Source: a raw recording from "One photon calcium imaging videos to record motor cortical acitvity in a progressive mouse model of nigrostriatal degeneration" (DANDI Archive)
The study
The authors use MitoPark mice, which progressively lose nigrostriatal dopamine neurons, and control mice. They image primary motor cortex (M1) repeatedly at several ages during a reach-to-grasp task, to ask how cortical activity and skilled movement relate to declining striatal dopamine.

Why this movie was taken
It is one of many sessions in that series: MitoPark mouse ncb2752, 16-week age point, freely moving. Virally delivered CaMKII-GCaMP6f (brighter when calcium rises as neurons fire) labels excitatory neurons in M1 opposite the dominant paw; the file lists layer 5 corticospinal cells. A head-mounted one-photon microscope views them from the side through a prism lens. Left: fluorescence with out-of-focus glow; any vessels look dark. Right: local dF/F, with field-wide changes removed and each pixel zeroed at its 25th percentile, from -0.5% (black) to +6.1% (white); active neurons flash bright, but vessel edges can also show with motion or width changes. Recorded at 20 Hz; 7 raw frames are averaged per movie frame (about 0.35 s), so fast events are blurred. This excerpt, not chosen for its content, runs 0 to 59.45 s. No motion or bleaching correction; no reach times; scale not recorded.

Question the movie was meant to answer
Which M1 neurons are active during the session, when, and how does this compare across ages and with control mice?

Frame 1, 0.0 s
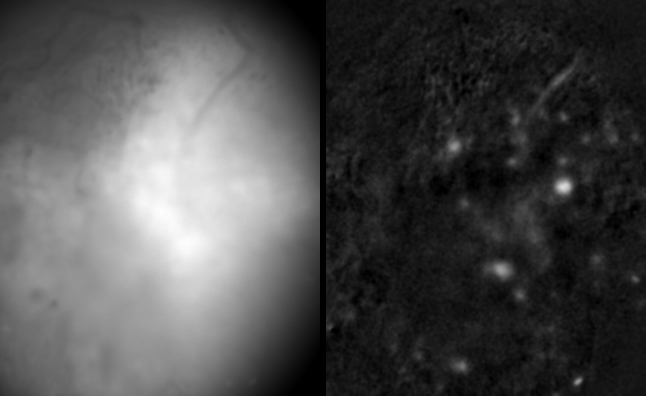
Excitatory neurons of the primary motor cortex are firing sparsely here, with a handful of cells active against a mostly quiet population. Pyramidal cells combine sensory, premotor and thalamic input, and corticospinal cells of layer 5 carry the result to the spinal circuits that move the forelimb. When such a cell spikes, voltage-gated channels admit calcium, and GCaMP6f brightens within tens of milliseconds and fades over hundreds, so each flash probably reports a short burst rather than one spike. Dopamine loss in MitoPark mice would act on this cortex largely through basal ganglia–thalamic loops, and also through the sparser direct dopamine input to M1; the series asks whether activity changes as that loss advances.

One round, soma-sized spot is strongest, a second, elongated one may be two overlapping cells, and several fainter spots suggest weaker, decaying or deeper activity. The diffuse haze between them could be neuropil or out-of-focus cells. The raw fluorescence is dominated by steady glow, so brightness there does not identify active cells. The streak in dF/F follows a dark vessel, so it more likely reflects vessel movement or width change than firing. One frame cannot link this pattern to reaching or to dopamine loss.

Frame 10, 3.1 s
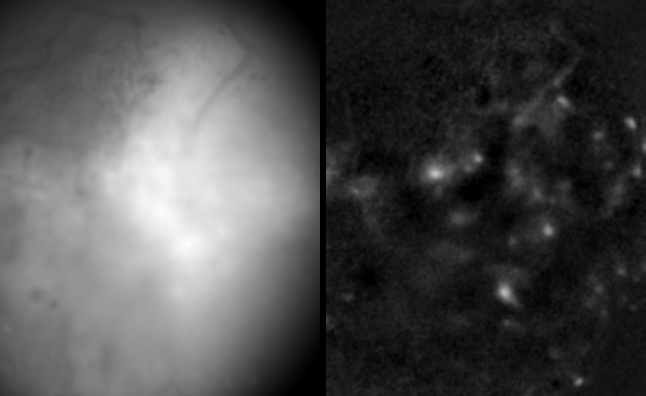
The active set of M1 excitatory neurons turns over within about three seconds, with cells joining and dropping out at different times rather than in one shared burst. The strongest cell of the first frame fades steadily and is almost gone by 2.8 s. That is slower than GCaMP6f usually decays after a single spike, so the cell probably began with a large calcium load, or kept firing at a falling rate.

Other cells take over in staggered order: one toward the field edge peaks near 1.4 s, a small one in the middle near 2.1 s, and the latter's larger neighbour brightens through 3.1 s. The cell lighting up below the earlier elongated pair is offset from it, so it is probably a different neuron. Shifting recurrent and thalamic drive, with local inhibition, could produce such a relay, but no reach times tie it to movement. One small spot near the lower edge stays bright throughout, suggesting sustained firing or a non-neuronal signal.

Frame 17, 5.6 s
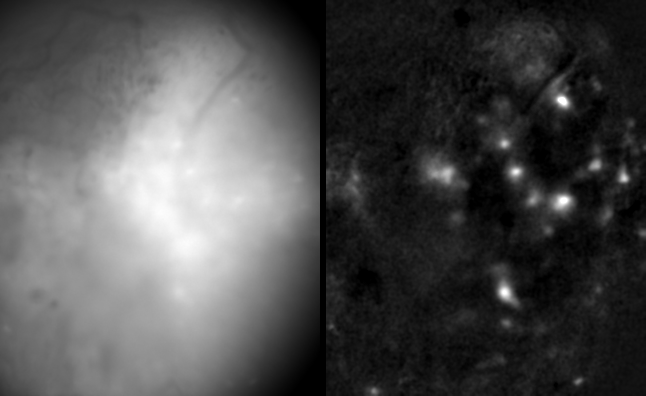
M1 has moved from a loose relay to overlapping activity: several excitatory neurons on one side of the field are recruited one after another and stay active together. A central pair brightens by 3.8 s, and by 4.9 s mainly one compact cell remains. Its larger neighbour emerges around 4.2 s and is strong by 4.9 s, a cell beside the vessel that has been climbing since about 3 s reaches the display ceiling by 5.2 s, and another joins by 5.6 s. GCaMP6f responds much faster than these rises, so the cells are probably firing repeatedly and building up calcium. Shared thalamic or recurrent excitation could do this.

The earlier small middle cell fades, while the cell below the cluster stays active. The vessel shows paired dark and bright edges, suggesting slight tissue shift, but the measured sideways movement is under half a pixel, too little to make changes of several percent at somata, so these are probably real calcium rises. A change of focus along the viewing axis cannot be excluded for the weaker cells, and nothing here shows that the mouse reached.

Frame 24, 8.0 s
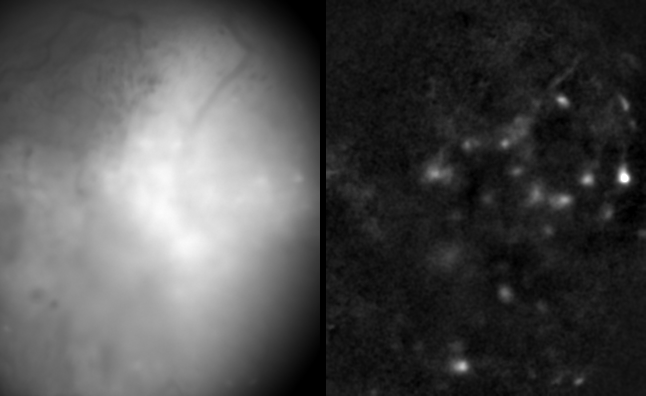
The overlapping activity in M1 is breaking up, and firing passes to other excitatory neurons. The elongated pair and a small cell near the vessel peak around 6.3 s before fading, while the cell beside the vessel, the large cluster cell and the cell below it decline over about two seconds. That exceeds the usual decay of GCaMP6f after a single spike, so their firing probably tapers as excitation weakens, inhibition grows or the cells adapt.

Meanwhile, a cell near the field edge strengthens to become the brightest. Its teardrop soma carries a thin process, probably an apical dendrite, which the prism's side view could capture lengthwise. Its neighbour fades by 6.3 s, and an adjacent but offset cell rises from 7.0 s, suggesting a handover between different neurons. Lower in the field, a cell that was weakly active at the very start and then fell silent brightens strongly by 8.0 s, so the same neuron probably fires again.

The vessel streak waxes and wanes, so movement may alter some intensities, but opposite changes among cells argue against a purely field-wide focus shift.

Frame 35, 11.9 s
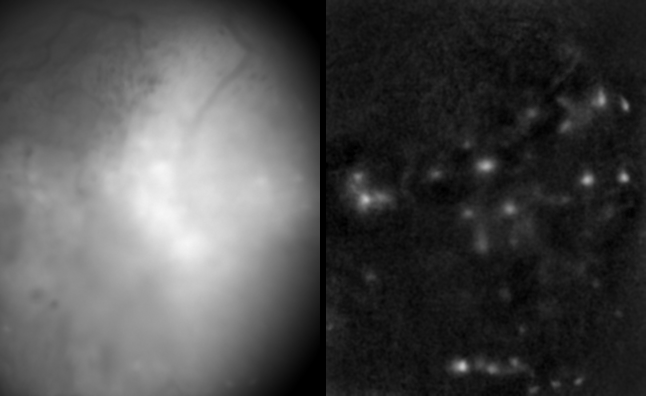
M1's firing moves to a largely new set of excitatory neurons, after a shallow dip around 10.5 s when several cells are dim together. The central cells and the group beside the vessel fade first, and the lower midfield cell, which brightens again to a second peak near 8.7 s, has lost about two thirds of that by 11.2 s. A central cell then emerges at 11.2 s and is strong by 11.9 s, joined by two smaller ones below it. A cluster on the opposite side builds more slowly, from haze at 9.4 s to distinct spots.

Not every cell follows this switch. The teardrop cell declines over seconds, its neighbour dims and rebrightens at 11.2 s, and the lower cell stays bright throughout, at the display ceiling for about two seconds, probably through repeated firing. The row beside it could be several somata or a beaded process. Changing synaptic drive probably redirects the activity. The vessel streak fades as the set changes, but sideways movement is under half a pixel, so it can hardly account for the strong cells; a focus change could still affect the haze.

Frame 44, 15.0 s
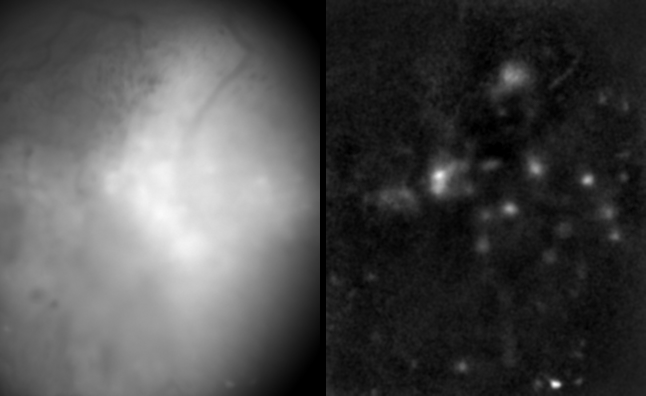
M1 hands its firing to another set of excitatory neurons, passing through a trough near 14.0–14.3 s when very few cells are strongly active, and the new set includes broad patches as well as compact somata. The teardrop cell, the cluster at the opposite edge and the lower row fade, most by 14.0 s. One compact cell runs on its own course, climbing to a peak near 13.3 s and then declining slowly, so it probably fired a sustained burst that tapered off.

Around 14.0 s, haze appears beside the earlier central cell. By 14.7 s it is a strong cluster with a bright core. A neighbouring cell builds alongside it, while a midfield cell dims and rebrightens. The large diffuse patch near the vessel, strong from 14.7 s, could be neuropil or out-of-focus cells firing together, but the vessel streak returns too, so a focus change may contribute to the patch.

The lower cell has dimmed to about a third. A different cell at the lower edge climbs from about 13.3 s and is near the display ceiling by 15.0 s, so the two take turns as separate, probably neuronal, sources.

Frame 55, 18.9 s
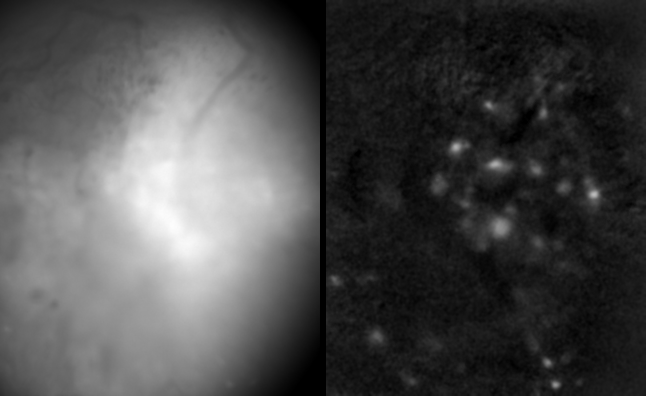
M1 passes activity from one partly overlapping set of excitatory neurons to another, mostly by gradual decline and staggered recruitment. The large patch near the vessel and the compact cell fade first, while a lower midfield chain strengthens by 15.7 s and then tapers. The cluster's core dims slowly, and its neighbour peaks around 16.4–16.8 s, so both probably keep firing at falling rates.

A small cell appears at 16.4 s, and a brighter adjacent neuron joins it by 18.2 s. By 18.9 s, an elongated cell that was faint at 15.0 s has brightened again, showing that cells can re-enter the active set; a large round soma and a cell toward the field edge also stand out. Recurrent and thalamic drive probably select these changing groups. At the lower edge, the cell that had just come on stays at its peak until about 16 s and halves by 18.9 s, while the earlier lower cell falls almost silent, so their calcium runs independently.

From 16.8 s, relief-like texture and a dark vessel edge indicate a slight tissue shift, so some of the weaker changes may reflect movement or focus.

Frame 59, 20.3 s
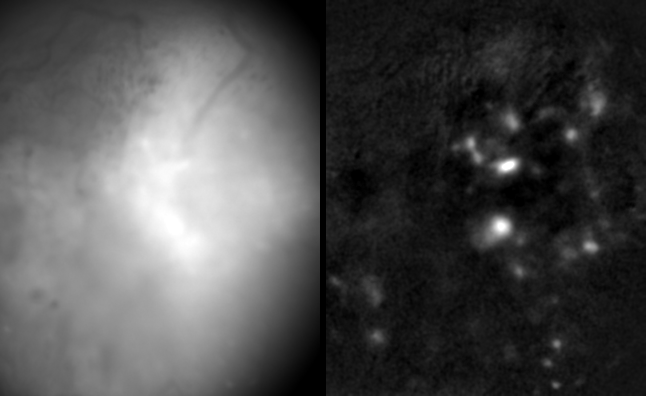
M1 recruits a new group of excitatory neurons within about a second, while two cells already active become its strongest members. The large round soma holds nearly steady until 19.9 s and then jumps by 20.3 s, so it probably fires a fresh burst on top of residual calcium. The central elongated signal first widens into two peaks at 19.2 s, then its other half takes over and climbs steeply, suggesting two overlapping neurons with firing passing to the second.

From about 19.6 s, cells beside the vessel and toward the field edge brighten in near-parallel, with more joining at 19.9 s. The previous edge cell and several midfield cells fade meanwhile, consistent with shared excitation plus local inhibition, though neither is measured here. The vessel's dark edge weakens as the new group rises, so a focus change may contribute. However, the round soma keeps its position and the field moves sideways by less than half a pixel, far too little to produce rises this large, which favours real calcium rises.

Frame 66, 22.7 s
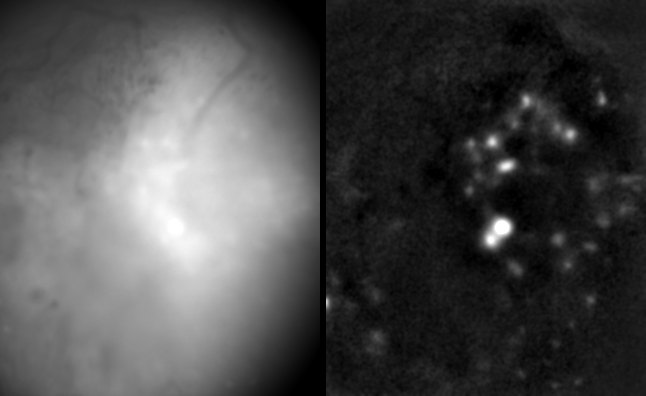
M1 keeps a stable core of excitatory neurons firing while the smaller cells around it change over. The large round soma brightens further and stays strong for over two seconds, well beyond a single-spike GCaMP6f response, so it is probably firing repeatedly; it also stands out more in raw fluorescence, though its dF/F centre is clipped at white. The haze beside it condenses into a distinct spot by 22.0 s, probably a second neuron joining in. The central elongated cell dips at 21.0 s and recovers by about 22.0 s, consistent with a fresh burst.

Beside the vessel, the elongated pair peaks near 21.0 s and fades as an adjacent cell rises and holds. A cell nearer the vessel emerges by 21.7 s, and the field-edge cell gains a close neighbour by 22.4 s. Shared local or thalamic drive could link these cells. The relief-like texture fades as spots sharpen, so refocusing may contribute, but the neighbours' opposite changes favour real activity differences.

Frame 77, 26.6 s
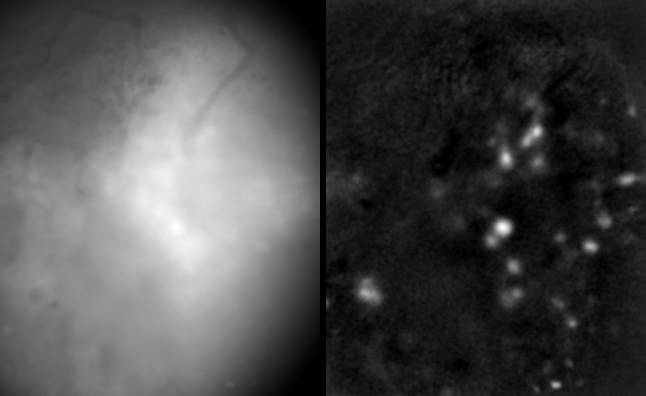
M1's excitatory network passes through a partly quieter phase and then recruits again, while one neuron keeps firing across the gap. The upper group and the cells toward the field edge dim together by 24.1 s, and the number of strong cells reaches its low point near 24.8 s, consistent with loss of shared drive. The large round soma stays clipped through 25.9 s and only then eases, so its calcium has been held up for several seconds, probably by repeated bursts; its neighbour declines much earlier, showing that their firing is not locked together.

The central elongated cell gives way around 24.1 s to a slightly offset, teardrop-shaped signal. The round soma does not move, so this is probably an overlapping second neuron.

From 25.9 s several cells toward the field edge, one below the soma and a cluster on the opposite side brighten, and an elongated pair beside the vessel is strong by 26.6 s. Relief texture and a dark vessel edge return, so weaker changes may be affected, but sideways shift is too small to make the strong ones.

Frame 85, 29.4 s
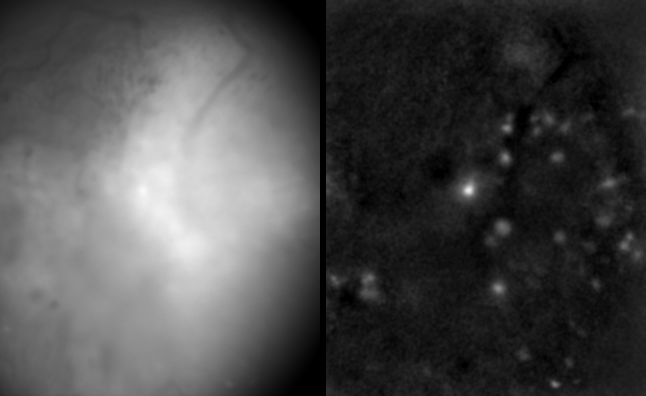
M1's recruited group winds down over about two seconds, and then one neuron climbs within about a second to become the strongest in the field. The large round soma fades steadily, and its bright point in raw fluorescence sinks back to where it was before the episode, so its long firing is probably tapering as calcium is pumped out faster than spikes bring it in. The pair beside the vessel dims by 27.6 s, whereas the compact cell next to it stays strong until about 28.0 s before declining, so their shared recruitment does not end together.

The new neuron is barely evident at 28.3 s, strong by 29.0 s and brighter still at 29.4 s. GCaMP6f responds to spikes within tens of milliseconds, so a climb this long points to firing spread over about a second rather than one brief burst; its halo is probably scattered light or active neuropil. A midfield cell below the round soma also appears by 29.0 s, perhaps through common drive. The vessel's dark edge lengthens meanwhile, so tissue shift or a focus change may contribute to weaker changes, including dimming near it.

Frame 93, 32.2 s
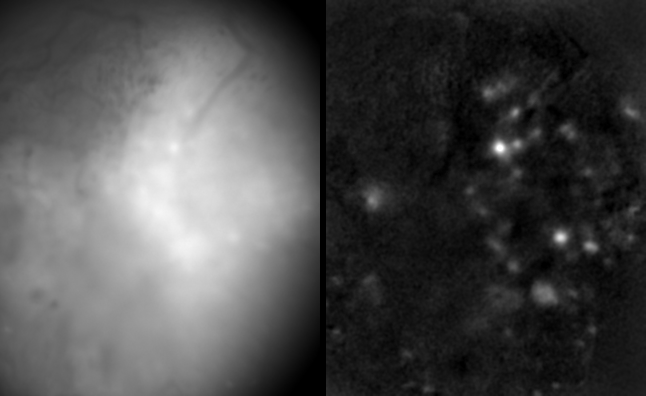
M1 passes through one of its quietest moments and is then recruited again. Around 30 s only two or three cells are strongly active. The neuron that burst at 29.4 s loses half its signal within about a second but then decays slowly, and about a quarter remains at 32.2 s, so it probably keeps firing at a low rate or clears the rest of its calcium slowly. A weaker set shows by 30.4 s: an elongated cell near the vessel, a compact one beyond it that peaks near 30.8 s, two small midfield cells and a large, soft soma that is probably out of focus.

Between 31.1 and 31.8 s the set switches and strengthens. A round soma becomes brightest where the elongated cell was, either the same neuron firing harder or an overlapping one. A midfield neuron, weak at 29.4 s, intensifies alongside a new neighbour, and a distant cell follows by 32.2 s. Shared drive could recruit them together. Relief texture returns during this switch, so refocusing may contribute to weak signals, but the large soma persists and sideways shift is too small to produce the rises in the two brightest cells.

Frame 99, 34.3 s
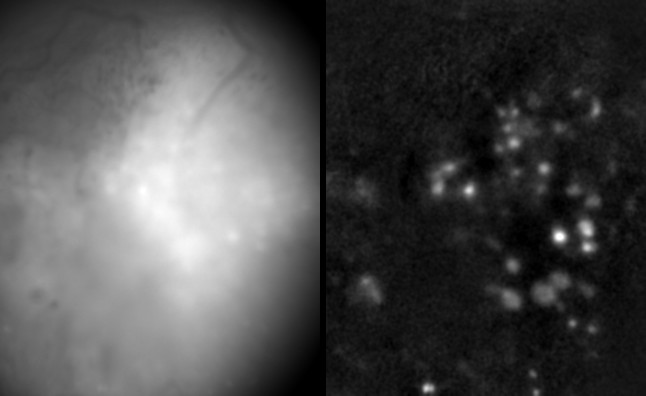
M1's excitatory network widens its active set while keeping a core from the last switch. The round soma near the vessel fades within about a second, so its burst was brief. The midfield neuron instead climbs until about 33.2 s and stays bright through 34.3 s, probably by repeated firing, and the cell just above its existing neighbour appears at 32.5 s and builds steadily.

On the other side of the quiet centre, the neuron that burst at 29.4 s fires again: at the same site, its fading signal turns upward at 32.9 s and peaks near 33.6–33.9 s, higher than before. Next to it, a curved group rises from haze to separate spots by 34.3 s, either several somata or cells joined by processes. Stepwise local excitation could produce this order. The large soft soma gains similar, probably out-of-focus neighbours, and a cell at the lower edge lights up over the same period.

The vessel edges are strong around 33.2 s and gone by 34.3 s, so refocusing may help reveal late cells, but the staggered rises and simultaneous fading elsewhere argue that firing changes too.

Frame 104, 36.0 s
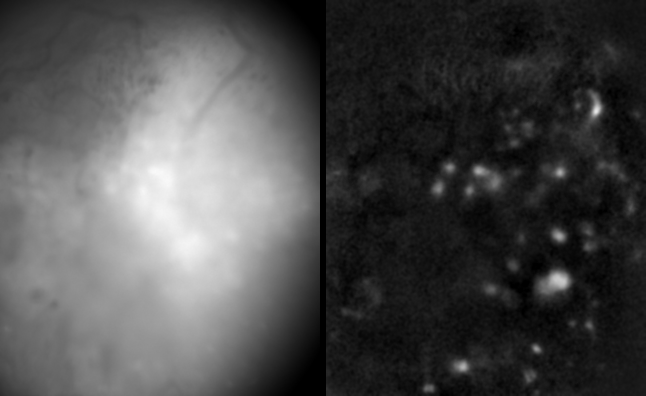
M1's excitatory neurons replace the expanded set piece by piece, neighbour by neighbour. The midfield neuron and its two companions taper over the whole interval, so their firing is probably falling while calcium is cleared. Of the two large, soft somata, the fainter one begins to climb around 35.3 s and dominates by 36.0 s, while its partner changes little, so the rise is probably its own burst rather than refocusing of both.

Across the quiet centre, the leading cell declines from the start, and one member of the curved group peaks near 35.0–35.3 s. Two adjacent signals emerge from haze and are strong by 36.0 s. Their sites differ from the leading cell's, so this is a handover between neurons. A lower cell also builds from about 35.0 s, at the site that was active near 10 s, so probably the same neuron returns.

The crescent near the field edge brightens sharply after 35.7 s; it could be a curved process or soma. Arc-like texture lies nearby, but the small sideways shift could supply only about a tenth of this rise, so real calcium is more likely than displacement.

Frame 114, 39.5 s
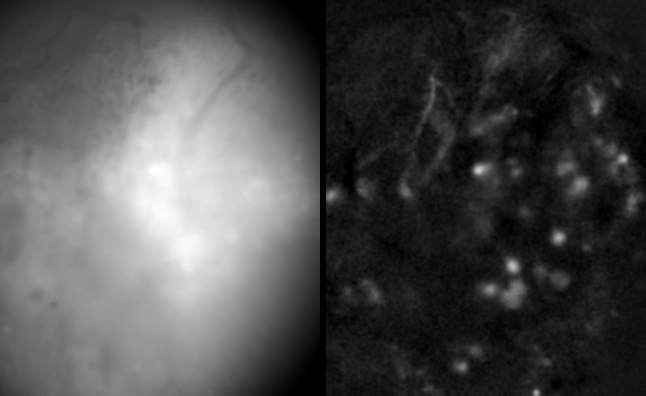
M1 concentrates its firing in three widely separated excitatory neurons and then recruits a new local group. One of the adjacent central signals becomes a compact cell, sits at the display ceiling from 36.8 to 38.8 s and then declines. A cell near the lower edge reaches the ceiling and leaves it over almost the same period, far from the first, so distant cells can share a firing episode. The midfield neuron dips until about 37.1 s and then climbs steeply to peak near 38.1 s, so its earlier taper was a pause before a fresh burst. The large, soft soma fades from about 37 s, so its drive is probably weakening.

By 39.5 s three neighbouring signals stand out near that soma: one re-brightening, one building since 38.5 s and one newly broad. Local excitation could link them. The crescent keeps its shape while fading, making a cellular source more plausible.

Long, branching lines appear by 39.5 s. One reaches a soma-like spot and could be an active apical dendrite, but the lines partly follow faint dark tracks in the raw image, and dark vessel edges emerge just before, so vessels changing width or focus are at least as likely.

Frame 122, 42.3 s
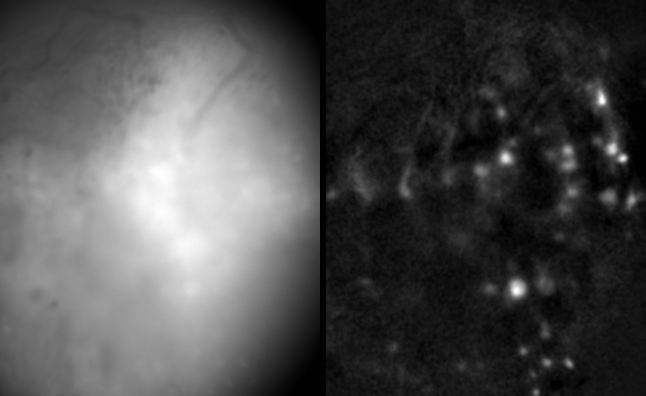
M1's excitatory network reaches its broadest strong recruitment so far, around 40.2–40.6 s, as firing spreads from the midfield to neurons near the field edge; then one midfield cell bursts abruptly. The edge group rises together from 39.5 to 40.6 s, suggesting shared drive, but its members then diverge: one stays clipped until about 41.6 s, the teardrop-shaped cell climbs to about 42.0 s, and another cluster declines as two signals appear below it by 42.0 s. The earlier dominant central cell fades by 40.6 s while its neighbour takes over and holds, and the midfield neuron tapers almost to nothing.

The broad signal among the three near the soft soma dims and separates, then a compact cell there jumps between 42.0 and 42.3 s without the field shifting enough to explain it, a fresh burst from the same neuron or an overlapping one.

The branching lines and their soma-like spot vanish by 40.9 s and return together at nearly the same places by 42.0 s. This shared waxing and waning favours vessels changing width or focus over a single dendrite, without settling it, so weaker changes near them are uncertain.

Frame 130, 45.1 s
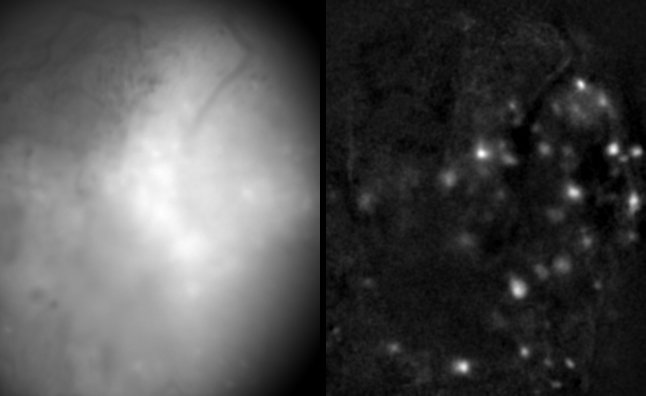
M1's excitatory neurons shift from the midfield burst to a scattered new set, recruited stepwise. The midfield neuron holds near its peak until about 44.1 s and then declines, so it probably kept firing for nearly two seconds before its drive weakened. Next to it, one soft signal gives way to an offset spot by 43.7 s and then to a pair, suggesting a handover between neighbours.

Beyond the quiet centre, one cell climbs between 42.7 and 43.7 s and stays bright. The central cell dims by 43.4 s as an adjacent one appears, becoming strong by 44.8 s. Near the field edge, another cell reaches the display ceiling around 44.1–44.8 s, and a distant lower cell rises over the same period, so shared drive may reach separated neurons.

The teardrop cell fades while a diffuse patch grows beside it, probably neuropil or out-of-focus somata. However, a dark vessel edge follows, so tissue shift or refocusing may contribute to the patch. The branching lines fade, return by 44.1 s and fade again, together and in the same places, which again suits vessels better than independent cells.

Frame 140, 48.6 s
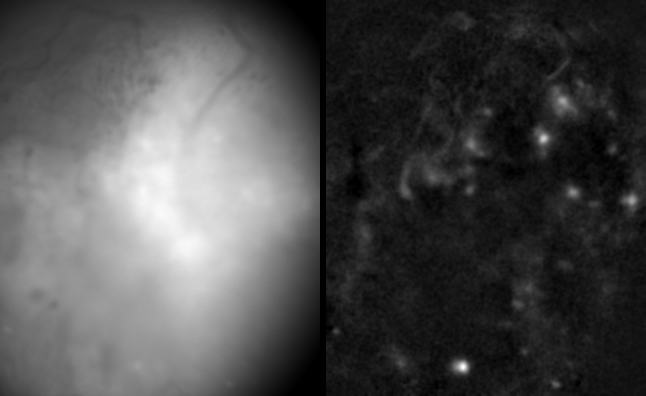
M1's excitatory network sinks into a quieter phase as its scattered set winds down, then one neuron beside the vessel fires strongly. The midfield neuron fades steadily through 46.9 s, the central cell and the field-edge pair decline too, and the two soft neighbours follow from about 47.6 s, so shared drive is probably weakening. The cell beyond the quiet centre stays bright until about 47.9 s and only then dims, while a distant lower cell holds throughout, so these neurons do not simply follow the group.

Near the central cell, a band of overlapping signals appears by 45.8 s and fades by 47.9 s. It outlasts the branching lines, which are gone by 46.9 s, so some of it is probably neuronal. At the midfield neuron's site a broader patch swells around 47.6 s and fades by 48.6 s, either neuropil, deeper cells or a focus change.

Beside the vessel, an elongated pair wanes before a compact cell brightens between 47.9 and 48.6 s, more than doubling its signal while sideways shift stays small, which suggests a fresh burst.

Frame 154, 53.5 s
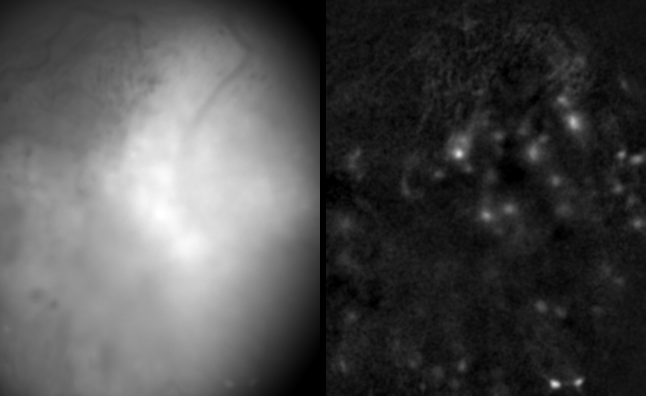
M1's excitatory neurons run through one more round of recruitment, sink near 52.5 s into the deepest lull so far, and then reignite with a partly different set. The compact cell beside the vessel peaks around 49.3 s and tapers over about three seconds without shifting position, so its firing probably falls gradually. The elongated pair above it fades sooner, while an adjacent neuron appears by 50.4 s.

The central band resolves into separate somata by 50.4 s and then dims, which supports a neuronal contribution to that band. A midfield pair joins by 51.1 s and persists through the lull. The distant lower cell, steady earlier, fades over several seconds, so it was probably in sustained firing that has ended.

By 53.5 s, a central cell and one beside the vessel, offset from the earlier pair, are strong, perhaps through renewed shared drive. Two spots at the lower edge are already bright at 52.8 s; each was bright earlier while the other was weak, so they are probably separate neurons. Relief texture leaves refocusing possible for weaker signals.

